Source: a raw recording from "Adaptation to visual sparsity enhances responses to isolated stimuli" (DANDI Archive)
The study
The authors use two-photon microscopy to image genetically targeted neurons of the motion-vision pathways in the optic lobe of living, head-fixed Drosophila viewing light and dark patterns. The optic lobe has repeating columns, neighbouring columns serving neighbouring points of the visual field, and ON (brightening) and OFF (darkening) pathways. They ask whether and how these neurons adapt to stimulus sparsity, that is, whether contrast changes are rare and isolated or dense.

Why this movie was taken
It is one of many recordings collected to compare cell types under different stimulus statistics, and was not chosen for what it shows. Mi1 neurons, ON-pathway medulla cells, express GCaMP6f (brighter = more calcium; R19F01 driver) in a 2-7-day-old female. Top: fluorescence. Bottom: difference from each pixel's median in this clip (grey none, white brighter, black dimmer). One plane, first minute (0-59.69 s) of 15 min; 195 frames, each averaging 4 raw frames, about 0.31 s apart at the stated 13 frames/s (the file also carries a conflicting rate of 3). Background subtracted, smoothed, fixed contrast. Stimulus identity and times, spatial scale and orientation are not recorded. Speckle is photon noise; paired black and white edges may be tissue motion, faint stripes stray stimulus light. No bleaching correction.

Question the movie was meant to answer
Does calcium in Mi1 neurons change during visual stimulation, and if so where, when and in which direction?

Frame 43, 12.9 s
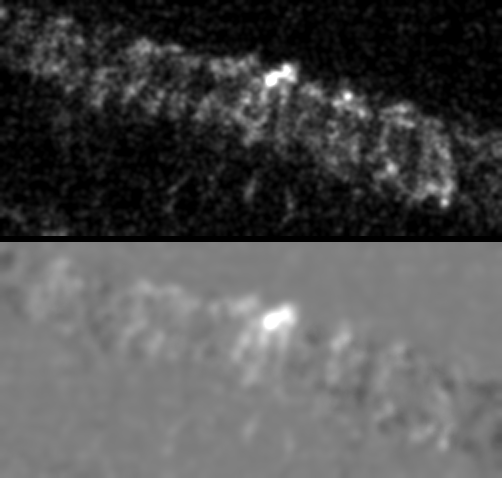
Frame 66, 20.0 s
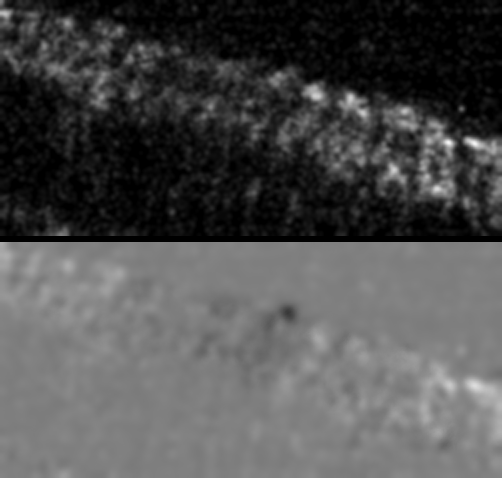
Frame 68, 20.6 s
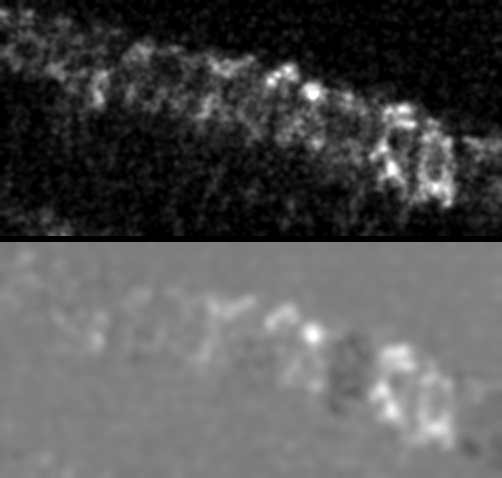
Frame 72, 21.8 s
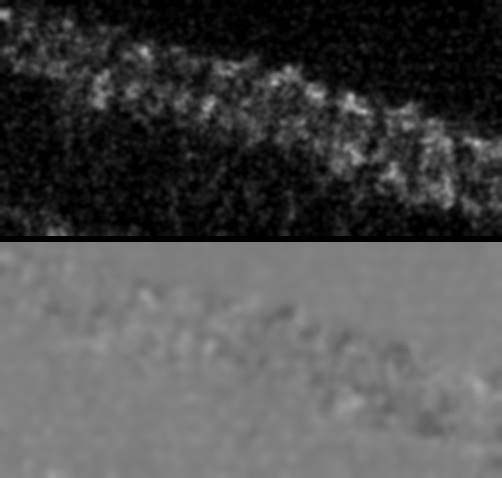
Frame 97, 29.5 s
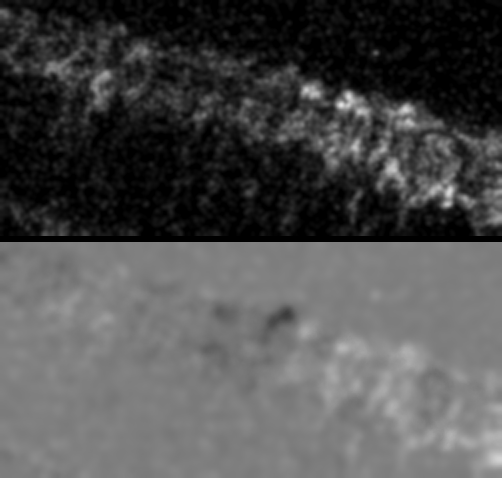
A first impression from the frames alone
One Mi1 column swings strongly both below and above its resting calcium, often opposite to its outer neighbour. The gap at 20.6 s, the isolated active column at 37.2 s and the intervening column of 49-55 s lie at the same place in the row and appear to be one column. Its whole arbor outline is low at 8.3, 20.6, 40.9, 49.2, 49.8 and 50.8 s, and high at 37.2, 51.1 and 54.5 s. The outer neighbour is high during the lows at 20.6, 40.9 and 49.2-49.8 s, and near or below its median at 37.2 and 51.1 s. Both are raised together at 27.1-33.8 s, so the opposition is conditional. Tonic calcium that surround inhibition or local darkening can withdraw would explain this (inference). It would make Mi1 output signed about a resting level instead of a rectified ON signal.

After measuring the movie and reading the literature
One Mi1 column fluctuates independently of its neighbour
One column of fly Mi1 neurons really does get dimmer and brighter together along its depth, but over this minute it varied independently of the next column rather than opposite to it, and most of its apparent dips shrink when a quieter baseline is used.

First, what was not testable: no stimulus times, no receptive-field maps, no circuit block, and only the first minute of fifteen. The test that could be run, whether the two columns oppose each other, came out against the claim.

Mi1 cells repeat once per visual column, so a strip of their arbors maps local brightening. The reader saw one column (B) fall below and rise above its usual level, often while its outer neighbour (C) did the reverse, and proposed that a tonic calcium signal is withdrawn.

What is seen, in one column of one movie: the swings are real. At 9 of 9 named times B has the stated sign relative to its median, from -44% to +52%. Upper and lower halves agree (r=0.90), noise is at most about 6%, and registration changes nothing material. One cell is not proven: the left half brightens more than the right.

The opposition is a selection effect. Of 14 B troughs, C was clearly high at 2 and clearly low at 4; of 14 B peaks, C was clearly low at 1 and clearly high at 3. Overall r=+0.11, and opposite excursions number 8 frames against about 15 expected. A negative stretch at 38-56 s (r=-0.32) is real but that unusual a window appears in a quarter of shifted controls. In four other Mi1 movies 0 of 176 adjacent block pairs were negative, a coarse test.

'Below resting' is mostly a display effect. The movie subtracts the median of an active trace. Against the column's own 20th percentile, four of the six named lows shrink to -14% or less; only 8.3 s and, weakly, 50.8 s stay low. Five of seven other columns dip about as often, although B's deepest dip is marginally the deepest.

The likeliest account is two neighbours varying independently. That this reflects local contrast is inferred. Events about every 6.1 s at the strip's left end are shared with two other flies, so that end is very likely visually driven. Against extending this to B: it is not locked to those events and matches no place in other flies. The abrupt reversal at 50.8-51.1 s is also unexplained.

A residual real decrease in calcium is possible but would not be new. Mi1 is described as hyperpolarising to light decrement, and L1 activation lowers its calcium (PMC6079023). Against this, a Mi1 GCaMP6f study describes return to baseline, not below it, at light off (PMC13211874). The source abstract reports linear responses to dense stimuli; its full text could not be found. I rate the finding as ordinary.

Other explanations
Mechanisms of the residual low moments (8.3, 25.2, 50.8 s); not exclusive, so likelihoods need not sum to one.
1. Local darkening lowering a tonic Mi1 calcium through L1 (about 35%, untestable here). For: deepest lows survive alternative baselines; L1 activation lowers Mi1 calcium (PMC6079023). Against: no stimulus times.
2. Undriven baseline drift or decay to a floor (about 35%). For: positive skew in every column; two-component fit of B is favoured, main mode -0.08, high mode +0.29. Against: deepest lows lie below that mode.
3. Surround inhibition of B by C (about 5%). Predicts C high when B is low: 2 of 14, no excess opposition, flat lag correlation 0.02-0.16. Inhibition from elsewhere is untested. For: only the 38-56 s window, p=0.25 after scanning.
4. Spontaneous activity (about 15%): not excluded, as B is not tied to a stimulus event.
5. Motion, focus or stray light (about 3%): registered traces agree, both halves agree, background r=0.07.

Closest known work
Nearest opened: PMC6079023 (passages): states Mi1 depolarises to light increase and hyperpolarises to decrease, and shows L1 activation lowers Mi1 calcium. Same: Mi1 has baseline calcium that can be withdrawn. Differs: optogenetic, layers 8-10, no neighbouring columns. What is left as new: only neighbour opposition, which was not confirmed here, so nothing.
PMC13211874 (opened, passages): Mi1 GCaMP6f flash responses are a transient, then plateau, returning to baseline at light off (which speaks against an easy dip below rest); receptive fields have a fast ON and slow OFF subfield; C2 feedback reduces Mi1 gain.
PMC6845231 (opened, passages): describes Mi1 and Tm3 as ON-selective; small Mi1 calcium decrease to light when GluClalpha is lost.
PMC8371135 (opened, passages): contrast-opponent receptive fields with surround in Tm9 and CT1.
PMC10256145 and PMC11450186 (seen in search, not opened): contrast normalisation and luminance gain control.

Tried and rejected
Registration as cause of dips (no effect). Lagged B-C correlation (flat). Strip mean removed (r=+0.08). Sub-windows: first half r=+0.41, second half -0.23 (p=0.10), 38-56 s -0.32, not significant after window scan. Other adjacent column pairs: r=0.11-0.66; AB and BC the least coupled. Folding on the 6.1-s period: strong at the left end, absent in B and C. Searching other flies for a location matching B: none, while the left end did match in two, so the method can find a match. Four alternative baselines: opposition vanishes, 0-1 frames against 3-6.5 expected.
Processing: the movie averages 4 raw frames (0.31 s), which can hide faster anticorrelation but would not create opposite whole-column swings. Subtracting the clip median can and largely does create the 'below rest' appearance. The one-minute excerpt and choice of still frames created the impression of frequent opposition. Per-frame background subtraction is a single offset and could not oppose two columns.

